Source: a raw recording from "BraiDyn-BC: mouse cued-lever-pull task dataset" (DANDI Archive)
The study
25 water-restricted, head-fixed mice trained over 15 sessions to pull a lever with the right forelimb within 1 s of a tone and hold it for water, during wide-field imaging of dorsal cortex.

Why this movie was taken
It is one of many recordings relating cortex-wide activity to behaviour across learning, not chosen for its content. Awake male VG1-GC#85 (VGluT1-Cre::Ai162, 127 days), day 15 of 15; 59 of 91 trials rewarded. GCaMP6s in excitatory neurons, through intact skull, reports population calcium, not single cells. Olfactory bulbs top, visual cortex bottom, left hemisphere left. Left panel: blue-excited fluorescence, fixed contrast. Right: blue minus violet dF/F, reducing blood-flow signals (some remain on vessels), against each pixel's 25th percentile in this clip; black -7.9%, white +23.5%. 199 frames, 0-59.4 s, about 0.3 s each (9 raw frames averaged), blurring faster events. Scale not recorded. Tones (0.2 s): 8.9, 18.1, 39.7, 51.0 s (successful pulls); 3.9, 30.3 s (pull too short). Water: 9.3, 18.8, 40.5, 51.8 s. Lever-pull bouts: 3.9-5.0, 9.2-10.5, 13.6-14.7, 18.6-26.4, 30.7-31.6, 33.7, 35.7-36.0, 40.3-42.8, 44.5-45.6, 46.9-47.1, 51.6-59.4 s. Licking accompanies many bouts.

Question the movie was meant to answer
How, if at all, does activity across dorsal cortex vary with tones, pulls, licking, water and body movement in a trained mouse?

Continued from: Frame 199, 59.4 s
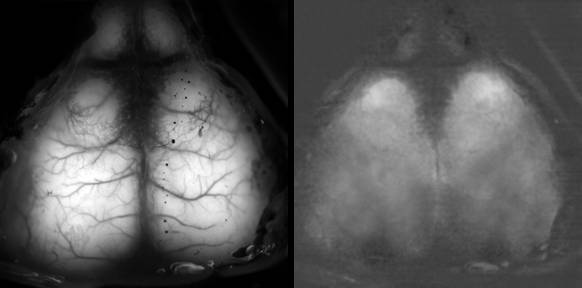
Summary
Excitatory neurons across dorsal cortex work as linked areas under shared thalamic, callosal and neuromodulatory drive plus area-specific inputs; GCaMP6s reports their summed calcium. In this mouse, cortex alternated between bilateral activity and widespread lulls. Frontal-motor cortex usually rose first, often in a single 0.3 s step while the mouse was nearly still. Limb, lateral and anterolateral somatosensory cortex followed as pulling, licking and body movement began, then often visual cortex and the bulbs, before signal fell again. This ran around the failed trials (1.5-6.9 and 28.5-33.0 s), rewarded trials (from 9.0, 17.4, 39.3 and 48.3 s) and a pull without tone or water (13.2-15.9 s).

The order varied. Somatosensory cortex led recovery at 23.7-24.6 s, with licking, and frontal activity lasted over two seconds without limb takeover before the 51.0 s tone. Lulls at 15.9, 23.4, 34.8, 48.0 and 56.4 s differed in which areas they spared; residual blood signal may have deepened them. At 59.4 s, recovery was spreading backward from frontal cortex.

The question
Partly. Limb cortex varies most clearly with body movement: its 2 s averages correlate 0.79 with the load sensor, and 0.80-0.83 for the forelimb area in four other task recordings. Frontal-motor cortex does not here (-0.19); it averages 8.6% when the mouse is still and 2.9% when it moves. It rose before five of six tones, without licks, so neither tone nor licking started those rises; only at 9.0 s did it not clearly lead the tone. The last five tones came 3.4-3.9 s after a lever bout ended, so anticipation is plausible, and motor cortex rises before expected stimuli elsewhere (PMC8186564). It is not proven: in the other task recordings frontal signal correlated positively with movement (0.27-0.57), and it also fluctuated in a resting mouse without tones.

Pulling and licking nearly coincide and cannot be separated. Forelimb activity was stronger on the right, the side of the pulling limb, in all nine main bouts; this was not general across mice, so posture, the other limb or individual differences may explain it. Rewarded pulls prolonged forelimb activity (3.4-4.8 s after onset, against 1.5-3.0 s unrewarded), but lever holding, drinking and movement were longer too. Anterolateral activity outlasted recorded licks by over a second (22.5, 43.2 s). Frontal signal stepped up in or just after the tone's frame at 9.0, 30.3 and 51.0 s, but across six tones this did not exceed chance. Lever displacement alone does not sustain activity (23.4, 56.4 s).

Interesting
1. Small medial limb patches stand a few points above their surroundings inside lulls, on the left at 33.6-35.4 s and on the right at 37.2-39.0 s. They could report a held contralateral limb or trunk posture. The persistence is clear; the cause is a guess. Paw tracking, then passive limb displacement or local nerve block, would test it.

2. Lateral, probably barrel, territory often stays low relative to active limb cortex around it (20.1, 24.6, 42.0, 52.8 s), but brightens in frontal phases (39.9 s). Whisking may pause during limb movement, or inhibition may suppress this area. The pattern recurs, but area identity is moderately certain. Whisker mapping and video, then interneuron imaging, could separate these explanations.

3. The olfactory bulbs peak 1.3-3.3 s after the start of every one of ten lick bouts, with or without water, and stay weak during still frontal phases (29.1, 59.4 s). Post-lick sniffing is plausible, with low-to-moderate confidence because slow blood signals could have a similar delay. Vessel signals along the midline also flash at every lick onset without measurable sideways shift of the image. Respiration recording, naris occlusion and calcium-insensitive fluorescence controls would test it.

